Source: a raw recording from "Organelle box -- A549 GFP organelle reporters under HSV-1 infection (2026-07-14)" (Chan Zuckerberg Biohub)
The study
Live A549 human lung adenocarcinoma cells, each well carrying one GFP-tagged organelle marker, are left uninfected or infected with mCherry-tagged herpes simplex virus 1 (HSV-1) at MOI 3 and imaged on a spinning-disk confocal.

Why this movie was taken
It is one field of an infected well (D3), from a collection that films several organelle markers with and without virus; this marker has 32 infected and 18 uninfected fields. It was not chosen for its content and may be uneventful. Top left: GFP listed as ATG101 (autophagosome formation sites), but the name is doubtful: the pattern matches EDC4 (P-bodies) on other plates, so lines may have been swapped. Top right: label-free phase, one plane. Bottom left: viral mCherry, which fills infected cells, one plane. Bottom right: Hoechst (DNA), one plane. Six frames, at 0, 3, 6, 9, 12 and 15 h after virus addition; 0.351 µm per pixel. GFP is a maximum projection that may miss part of the cell depth. Gamma is 0.7, contrast is fixed and bright parts can saturate. Bleaching, drift and focus are uncorrected. Cells can move, divide or detach unseen between frames.

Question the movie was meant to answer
Do the GFP pattern, cell shape, nuclear DNA stain and viral mCherry signal change over 15 h after virus addition, and if so, when and in which cells?

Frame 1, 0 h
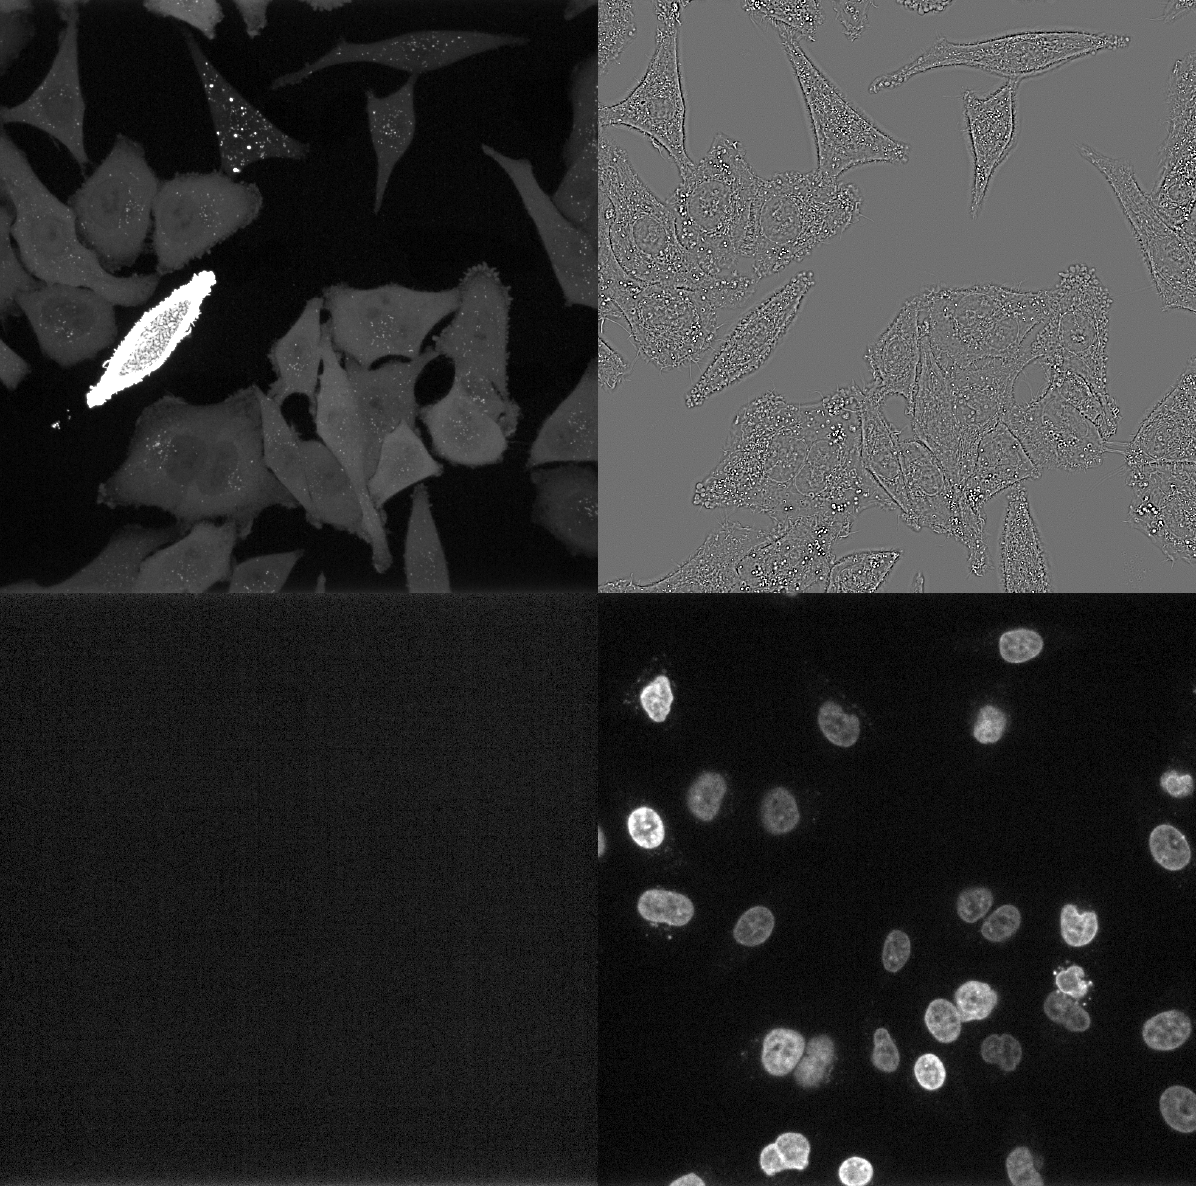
These A549 lung epithelial cells are still in their pre-infection state, spread flat in loose islands or stretched into spindles. No mCherry rises above background, as expected, since the virus must first deliver its genome to the nucleus and express its genes; the dark channel therefore cannot show which cells have taken up virus.

The GFP protein is mostly diffuse through the cytoplasm, with a few small puncta per cell. If it is ATG101, the puncta would be sites where the ULK1 complex starts autophagosomes; if EDC4, they would be P-bodies, where mRNAs are decapped and stored. This frame cannot decide between them. Cells already differ before any viral effect: one triangular cell carries many large, bright puncta, and one spindle cell is so bright that it saturates, probably from overexpression, so neither is a typical baseline.

Most nuclei are oval with textured chromatin. A few are lobed, one is ringed by DNA-positive specks, the upper island cell holds two nuclei, and one large spread body also contains two, either a binucleate cell or two closely apposed cells. Irregular or paired nuclei alone will not signify infection.

In other work, HSV-1 builds replication compartments that push host chromatin to the nuclear edge (PMC6832731), degrades mRNA through its vhs protein and can round cells up. Reports on autophagy differ: one found that 50-90% of basal activity persisted (PMC4403807), so lasting puncta would not rule out ATG101. The experiment asks which of these changes appear, and whether they track with mCherry.

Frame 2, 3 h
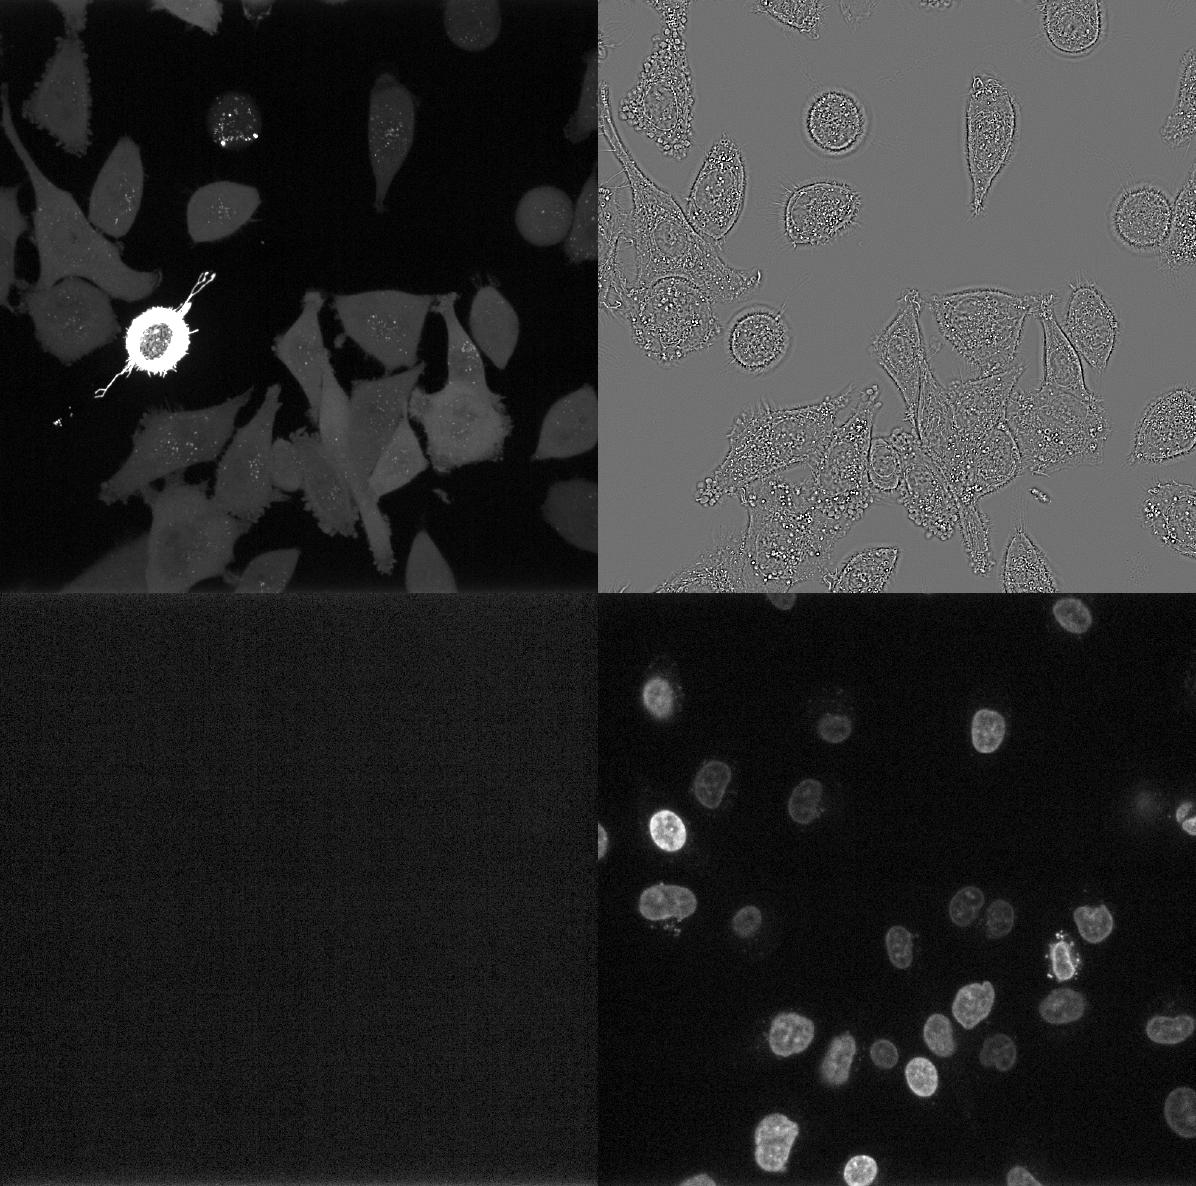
Many cells have pulled in and loosened their hold on the substrate before the reporter is clearly on. The cell with large puncta went from a triangle to a ball, and the overexpressing spindle cell rounded up, leaving branched retraction fibres where its ends were anchored. Others shortened into ovals, and cells now cover about 35% of the field instead of 45%, though much of the central island stays spread. The rounded cells show no condensed chromosomes, so mitosis is an unlikely cause. Uninfected fields of the experiment keep or gain cover over the same interval, which argues against imaging stress alone and favours an early effect of infection, perhaps of incoming viral proteins on adhesion. That is not proven, since a field in another infected well has not yet retracted. mCherry is at background everywhere except perhaps one rounded cell at the right margin, which is at the limit of detection.

GFP puncta persist in most cells, including the rounded one, but small ones are fewer, by about 40%. Uninfected fields lose at least as many, so this drop is not a sign of infection. Several rounded cells have smaller, dimmer nuclei, but rounding can lift nuclei out of the single Hoechst plane, so this does not establish chromatin change.

The large body with two nuclei has separated into two cells, so it was probably two abutting cells or unseparated daughters.

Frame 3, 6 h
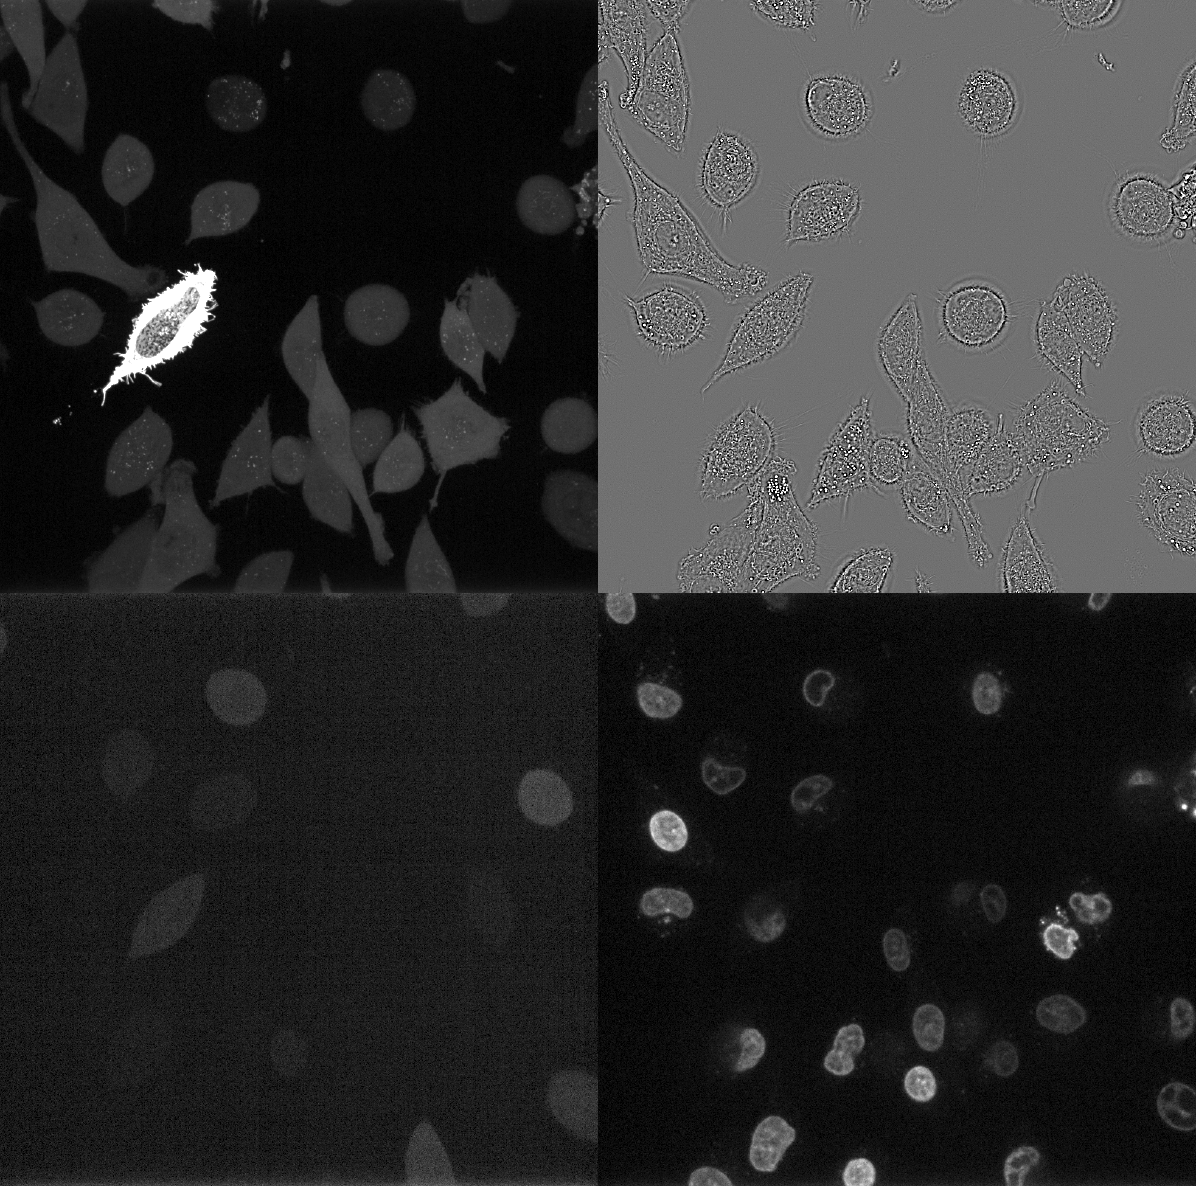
The virus has moved into gene expression and probably genome replication, but cells are not in step. mCherry is now detectable, faintly, in about ten cells, including the cell with large puncta, its two oval neighbours and the overexpressing cell. That last signal is not GFP bleed-through, since its saturated GFP gave none at 3 h. In several positive cells the host DNA has withdrawn to a thin rim around a dark interior, as expected if viral replication compartments are pushing chromatin outward. Most of the central island remains mCherry-negative with textured nuclei.

Several cells that were rounded or shortened at 3 h are now positive, supporting early infection as a cause. But the overexpressing cell has stretched out again, so rounding is reversible, while newly rounded cells lack mCherry. They may be following behind.

The largest GFP puncta have shrunk or dispersed in their infected cell, yet small puncta persist in positive and negative cells alike. At the field's edge, one cell has broken into blebs with bright DNA fragments, probably dying, without detectable mCherry.

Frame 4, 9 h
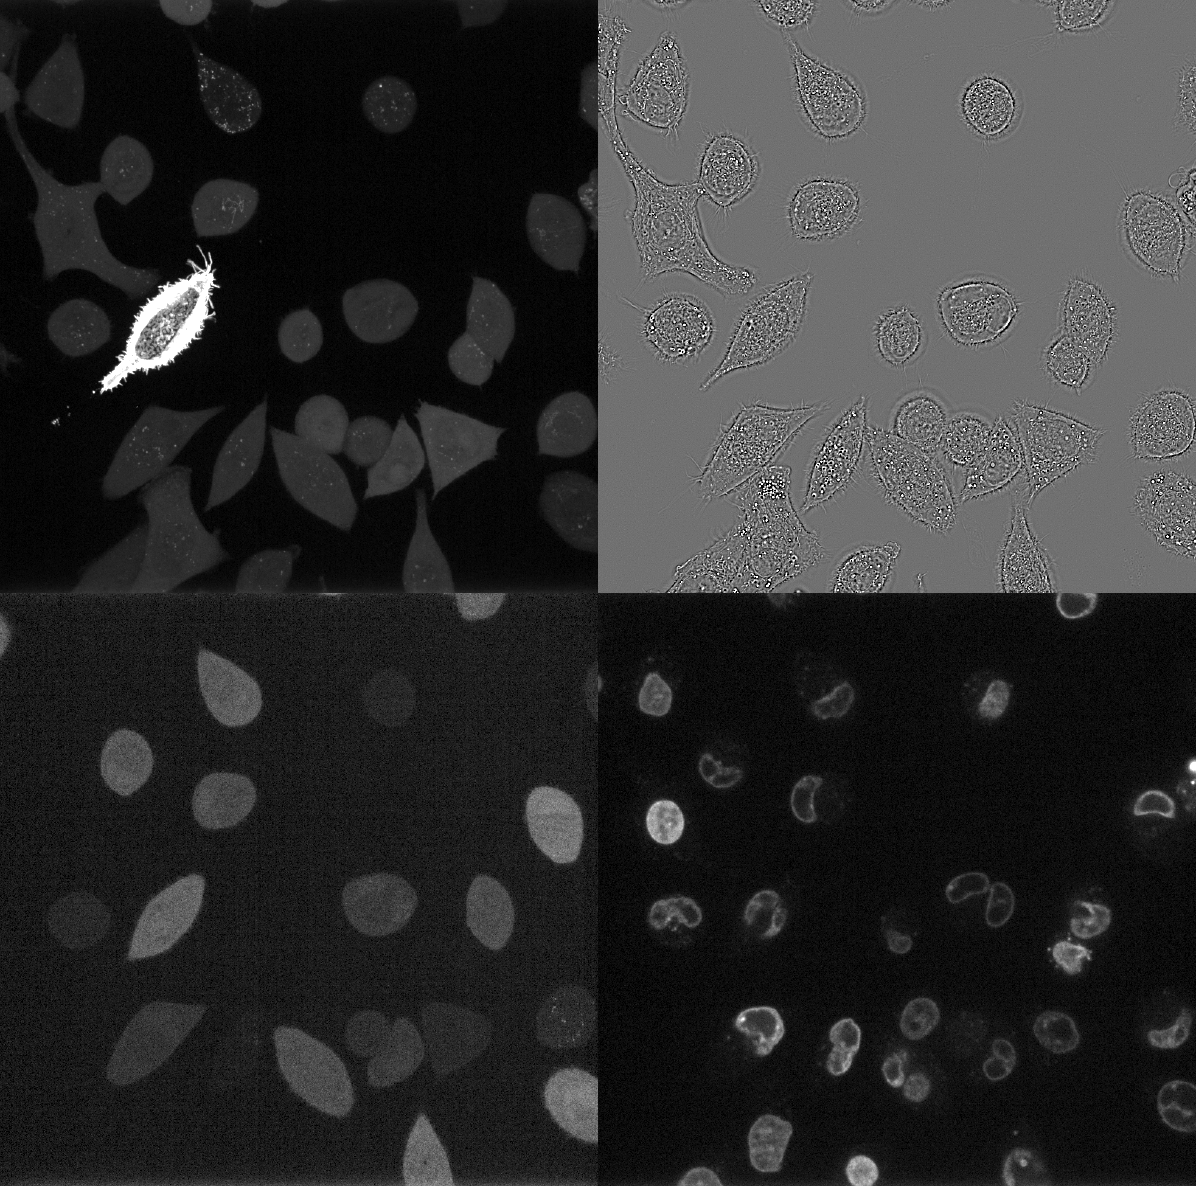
The virus has entered high-level gene expression, and more cells have joined. mCherry has risen sharply in the earliest positive cells and is now detectable in about twenty, including part of the central island and, very faintly, the GFP-punctate spindle. Several cells that were rounded and negative at 6 h are now positive, supporting the idea that they were following behind. Chromatin forms sharp rims, crescents and lobed rings around dark interiors in many positive cells, even dim ones such as the spindle, so nuclear remodelling does not wait for strong reporter expression. Large spread cells at the left remain negative with textured nuclei.

Rounding is not progressive: several positive cells have lengthened or respread. At 6 h a small round positive cell touched a negative neighbour in the island; one smooth oval body now lies there with two nuclei, one hollow and one still filled, and its mCherry is even from end to end. Fusion is the likelier reading, because separate touching cells elsewhere show an abrupt step in mCherry, but the merging itself fell between frames.

The cell with large puncta again shows many bright GFP puncta over dimmer cytoplasm, so their 6 h dispersal was only partial: small and medium puncta have returned, while the few very large bodies seen at first have not. Other infected cells keep few, and the marker remains unidentified. Specks of mCherry in one dim cell could be viral protein clusters or autofluorescent vesicles.

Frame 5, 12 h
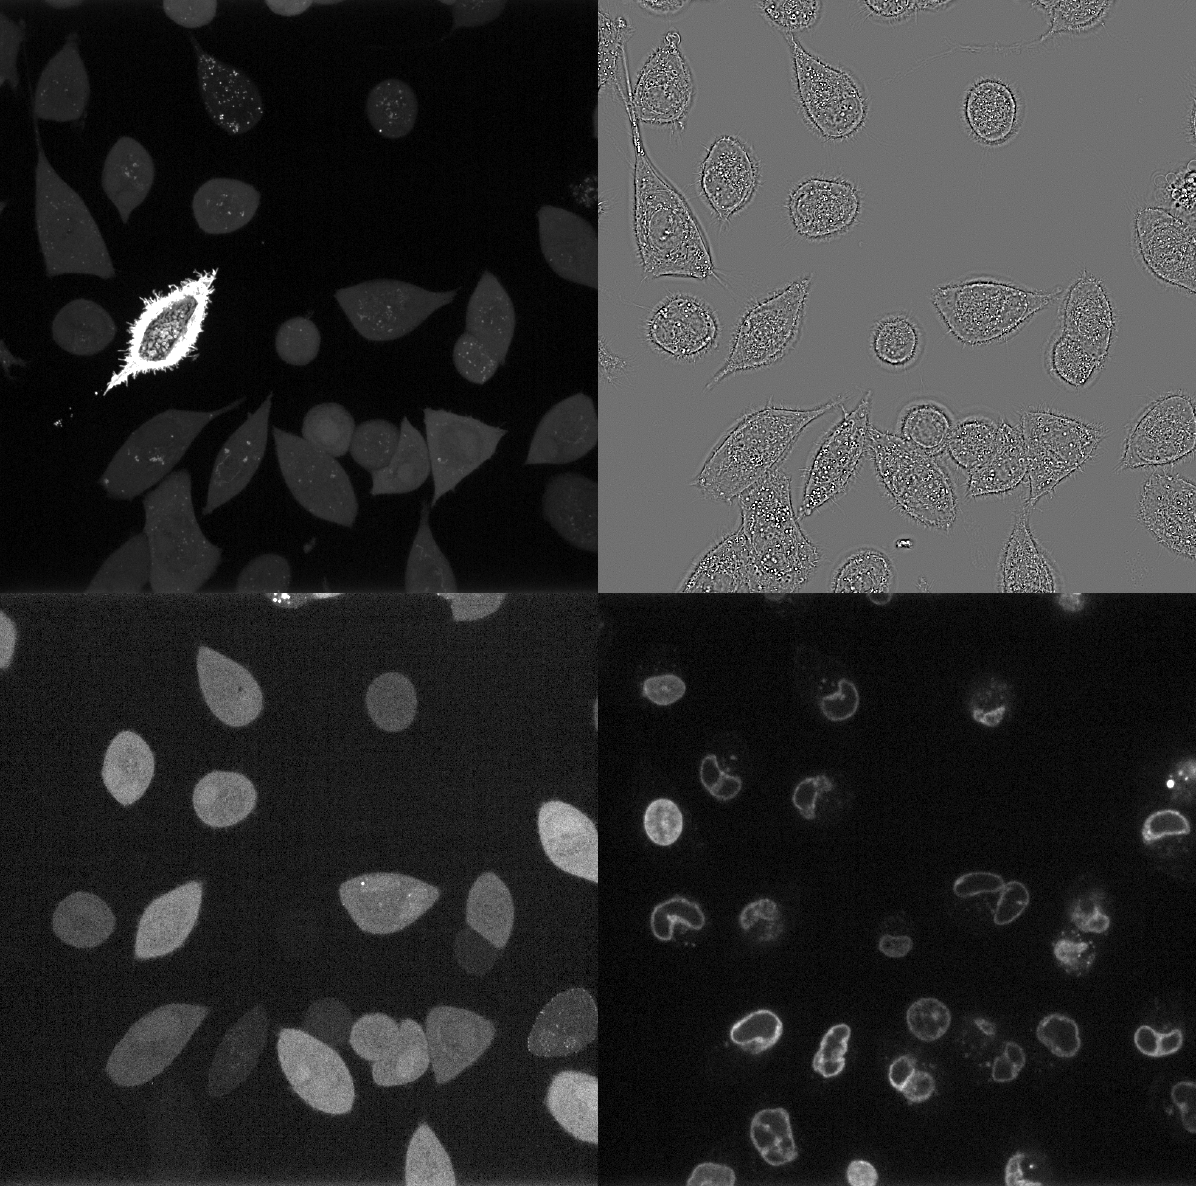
Late starters are switching on while the earlier cells keep producing. mCherry rises steeply in proportion in the triangular island cell, its two neighbours and two isolated round cells, which were dim at 9 h. The overexpressing and large-puncta cells gain about as much signal in absolute terms as the triangular and isolated cells, so their synthesis has not clearly slowed; they simply started earlier. The punctate spindle brightens. Four cells become detectable: the lower member of the right-hand pair, the upper round island cell, the lower-left spread cell and, only just, the small round cell. This staggering could reflect different viral doses, entry times or host-cell states; spread between neighbours is also possible.

In several infected cells mCherry is brighter inside the nucleus, perhaps simply because it diffuses into a volume free of organelles. Chromatin rims are spreading: the lower-left spread cell, textured and negative at 9 h, now has dark nuclear interiors with faint mCherry, and the second nucleus in the merged-looking oval has hollowed too. The order varies, since the upper round island cell makes faint mCherry while its nucleus is still largely textured. Two upper-left cells remain negative with filled nuclei.

GFP puncta have become more conspicuous in the central cell, the spindle and other infected cells, yet several strongly positive island cells stay mostly diffuse, so puncta do not simply follow mCherry level. mCherry specks persist in one cell and appear in the central one, which has elongated rather than rounded.

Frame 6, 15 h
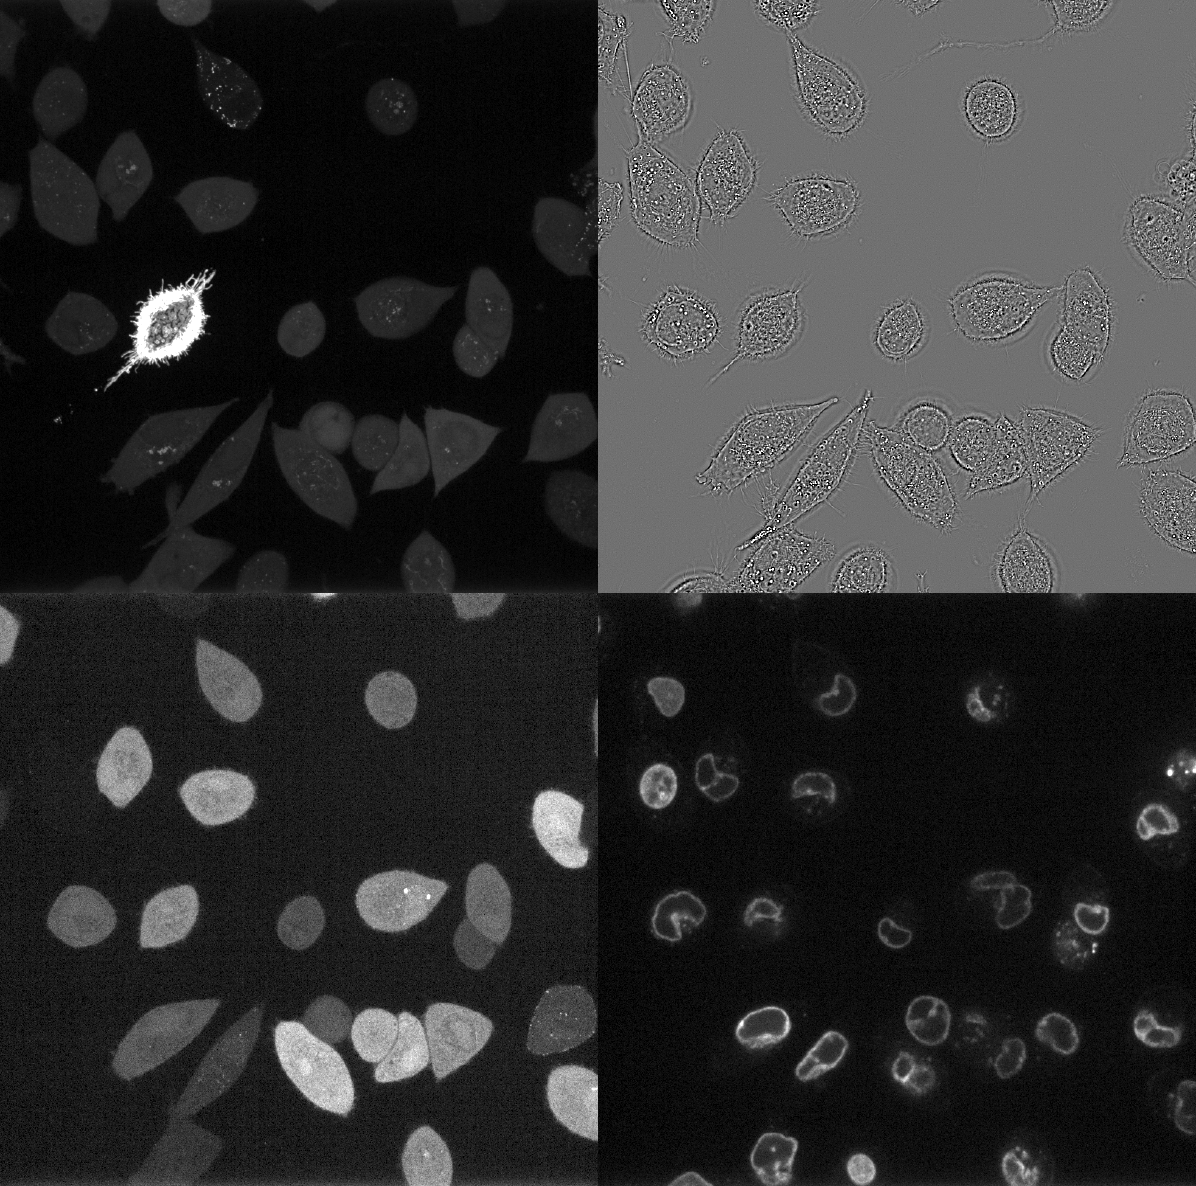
Infection is still spreading through the late starters. The small round cell, barely detectable at 12 h, now makes clear mCherry and its nucleus has hollowed, and the lower-left spread cell, whose nucleus hollowed first, has brightened several-fold. mCherry keeps climbing in the triangular island cell and its neighbours, but is nearly flat in the large-puncta cell and flat or lower in the overexpressing one, which have probably reached a balance of synthesis and loss, or bleach as fast as they produce.

One of the two upper-left cells has retracted its long process, its nucleus shows dark voids, and mCherry is now faintly above background throughout the cell, so it has entered infection and the voids are probably young replication compartments. The other remains negative with a filled nucleus.

The oval island cell with two hollowed nuclei still has one outline and no internal boundary, in keeping with fusion. A dark seam persists between two other bright island cells, which have stayed separate.

The central cell's mCherry specks now include two large bright ones, perhaps growing aggregates or vesicles. GFP puncta persist at varied levels in infected cells, so neither marker identity is settled. Diffuse GFP has about halved since 0 h in the two upper-left cells, which were mCherry-negative until now, so the fading does not follow the reporter. Most cells are still attached and intact at 15 h, with no widespread lysis.

